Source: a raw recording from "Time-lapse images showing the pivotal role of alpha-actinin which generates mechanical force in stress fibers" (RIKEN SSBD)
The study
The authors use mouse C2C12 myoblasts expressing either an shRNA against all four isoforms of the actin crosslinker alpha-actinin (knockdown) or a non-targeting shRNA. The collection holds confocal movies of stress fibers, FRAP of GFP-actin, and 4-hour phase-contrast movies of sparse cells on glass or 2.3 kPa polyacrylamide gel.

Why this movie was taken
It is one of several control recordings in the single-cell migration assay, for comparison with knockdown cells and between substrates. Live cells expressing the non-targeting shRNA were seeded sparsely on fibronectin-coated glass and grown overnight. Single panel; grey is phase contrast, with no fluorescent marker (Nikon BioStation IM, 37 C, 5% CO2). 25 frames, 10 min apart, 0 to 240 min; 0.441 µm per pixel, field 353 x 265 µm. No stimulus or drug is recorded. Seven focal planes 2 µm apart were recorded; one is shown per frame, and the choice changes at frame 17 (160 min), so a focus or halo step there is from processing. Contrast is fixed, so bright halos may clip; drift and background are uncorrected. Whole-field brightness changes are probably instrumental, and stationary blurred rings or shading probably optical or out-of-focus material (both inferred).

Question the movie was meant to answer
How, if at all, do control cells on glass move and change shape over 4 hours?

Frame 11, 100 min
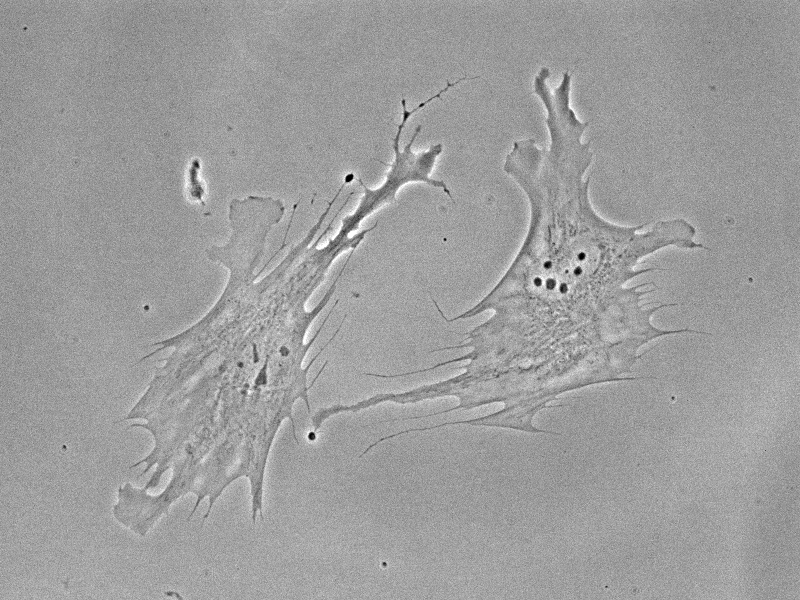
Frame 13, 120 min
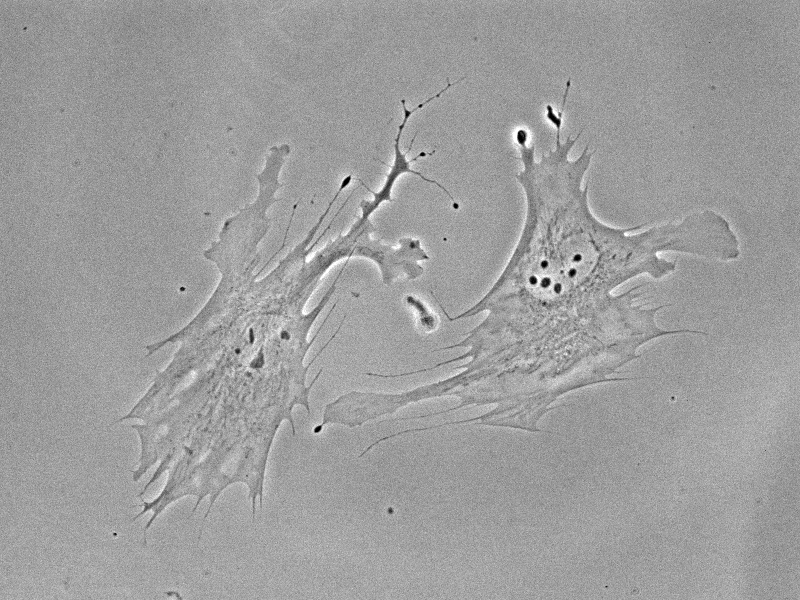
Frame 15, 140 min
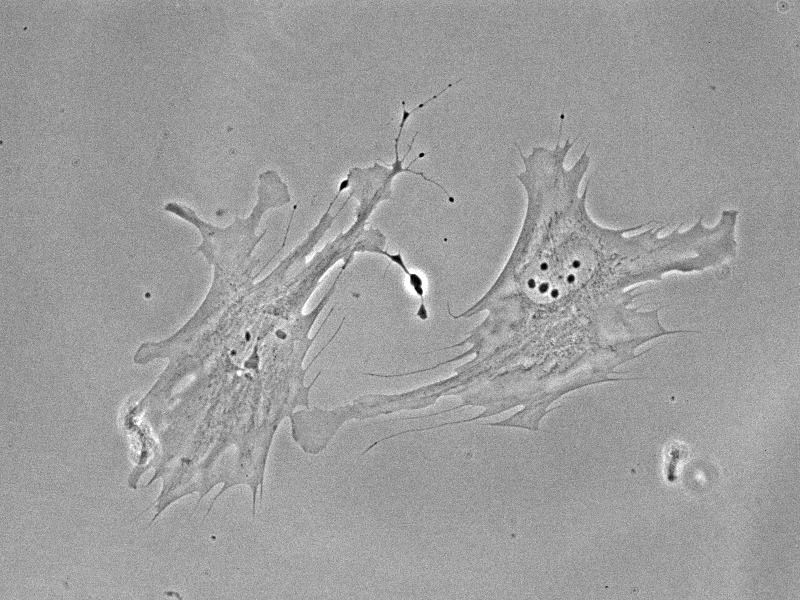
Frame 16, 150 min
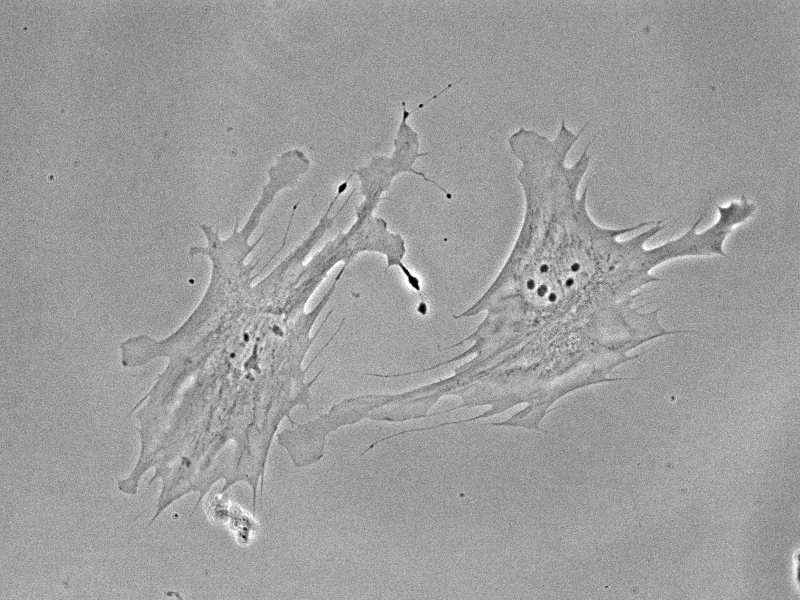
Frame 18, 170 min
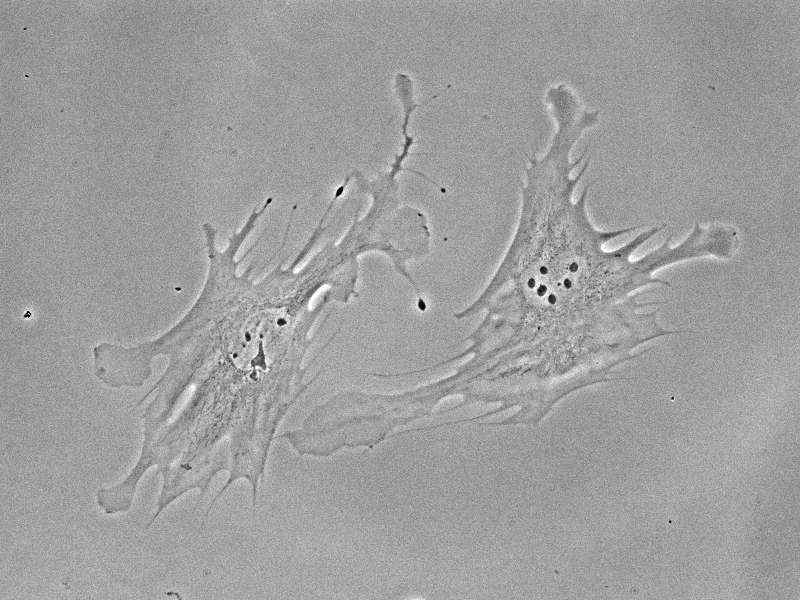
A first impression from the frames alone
One nucleolus changes from rod to triangle to branched mass, ending in a bulge of the nuclear edge. Seen: the rod-like nucleolus of 0-90 min becomes a triangle with a drawn-out tip by 100 min, as the nucleus reverses direction. By about 200-210 min it joins a smaller nucleolus, leaving a branched mass in a bulge of the nuclear edge that persists to 240 min. The neighbour's nucleoli stay round throughout. Known: nucleoli behave like viscous droplets that round up, so a lasting irregular shape suggests recent fusion or continuing strain. Inference: pulling on this nucleus deforms its interior, and the bulge could be an envelope fold or a small herniation. The first change precedes the focal-plane switch at 160 min; later detail partly depends on focus.

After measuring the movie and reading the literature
Moving nucleus: nucleoli deform, two appear joined
In one crawling mouse muscle precursor cell, nucleoli (the ribosome-making bodies) changed shape while the nucleus slid and turned back, and a small one lying in a pocket at the nuclear edge appeared to join a larger one without rounding up.

The decisive tests, other focal planes and envelope, actin or nucleolar markers, could not be run. What follows is one nucleus, seen once.

The elongated control myoblast begins with a rod nucleolus and four compact ones. Its nucleus slides to the lower left for about 90 min and then turns back, moving 13 um in 30 min without stage drift. Between 90 and 100 min the rod becomes a paler, wider triangle with a drawn-out tip. A second nucleolus stretches from aspect ratio 1.4 at 40 min to 4.5 at 100 min and partly recovers. The neighbour's six nucleoli stay compact in 25 of 25 frames. Whole-field focus therefore does not explain the change, but the neighbour moved less and is no control for motion.

A round nucleolus is pressed against the lower edge at 80-90 min, becomes pale fragments, and a pale blob then lies at the edge. From 160 min the blob sits in a bright-rimmed bulge. The bridge between blob and triangle rises from at most 0.20 of the fainter peak until 180 min to 0.36-0.67 at 190-240 min. That supports joining but does not exclude overlap in depth.

The best account is local strain on a moving nucleus. Seen are shapes, timing, bulge and bridge; force, fusion, identity of the blob and herniation are untested. Several measurements count against a simple version: an equally large shift at 50-60 min produced no triangle, two nucleoli distort before the reversal, one hardly changes, and the triangle's summed contrast drops 27%, so flattening at constant volume is not shown. The persistent irregular shape needs no continuing strain, since human nucleoli round over hours (PMC6879204).

In five other movies, 1 of 7 nuclei shows nucleoli reshaping as it shifts and broadens, and 0 of 7 shows a nucleolus in an edge bulge. Irregular and touching nucleoli are otherwise common, in control and knockdown cells, so shape alone is ordinary.

The raw data could contribute: one plane is shown per time, a fold can look like a bulge, overlap can look like fusion, and the bulge is clearest after the plane switch at 160 min. Nothing is averaged, and the first changes precede the switch.

The nearest known result is deformation and coalescence of nucleoli in cells squeezed through constrictions (PMC11574006). Only the unconfined setting and the nucleolus in a bulge remain as new, for 1 nucleus. The probable source paper (PMC9958379) could not be opened. The seven recorded planes at 90-240 min would separate fusion from overlap.

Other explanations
1. Overlap in projection, without fusion. For: one plane, 2 um spacing, no other plane available. Against: the bridge rises from 0.20 or less to 0.36-0.67 and lasts 50 min. About 0.3 for the joining step.
2. Envelope fold or groove rather than herniation. For: bright linear bands flank the triangle tip at 110-150 min. Against: rounded bright rim round the blob. About even; unresolved without an envelope marker.
3. Focus, local tilt or plane switch. For: the left nucleus loses edge contrast from 40 min, nucleoli pale locally, the bulge is clearest after 160 min. Against: triangle and N2 stretching at 80-150 min are in one plane, outlines change rather than merely blur, the neighbour stays compact, cytoplasmic texture is steady (13-16). About 0.1 for the deformation, 0.25 for the bulge.
4. Ordinary irregular nucleoli held by chromatin (PMC13144362). For: common in this dataset; in a knockdown movie nucleoli also touch in a rounded nucleus without this movement. Against: change within 10 min at reversal. About 0.15.
5. N5 dissolved and the later blob is another body. For: its summed contrast fell to about a quarter at 110-140 min. About 0.25.

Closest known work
Nearest: PMC11574006 (opened by passages): nucleoli elongate, split and coalesce as nuclei squeeze through microfluidic constrictions, and stay fused afterwards. Same: nucleolar deformation and joining with nuclear deformation. Differs: imposed constriction and fluorescent markers; here an unconfined cell on glass and a nucleolus in an edge bulge. Left as new: only that setting and the bulge, in 1 nucleus.
PMC6879204 (opened by passages): coalescence takes hours. Same: slow rounding. Differs: no cell movement or bulge in the passages read.
PMC13144362 (opened by passages): Ki-67 and chromatin keep nucleoli irregular.
PMC13761373 (opened by search words, only its abstract seen): nuclear blebs are plastic and may be long-lived; no passage on nucleoli found.
PMC11883274, PMC11883270, PMC3206950 (abstracts only): nuclear blebs or herniations; nucleoli not mentioned.
PMC11347286 (opened by passages): actin cap and alpha-actinin affect nuclear shape.

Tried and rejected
Stage drift: rejected. Whole-field focus as cause of the triangle: rejected with the neighbour and texture; a local focus change is not fully excluded. 'Reshaping begins at the reversal': true only for the triangle. Motion alone: not enough (50-60 min). Mass conservation: dropped, because summed contrast varies by 27% before the plane switch and the neighbour's rises about 20% after it. Automatic solidity counts in other movies caught cell edges and granules, so the comparison is visual. In a check tracking of N5 jumped to the rod from 30 min; N5 values come from checks.

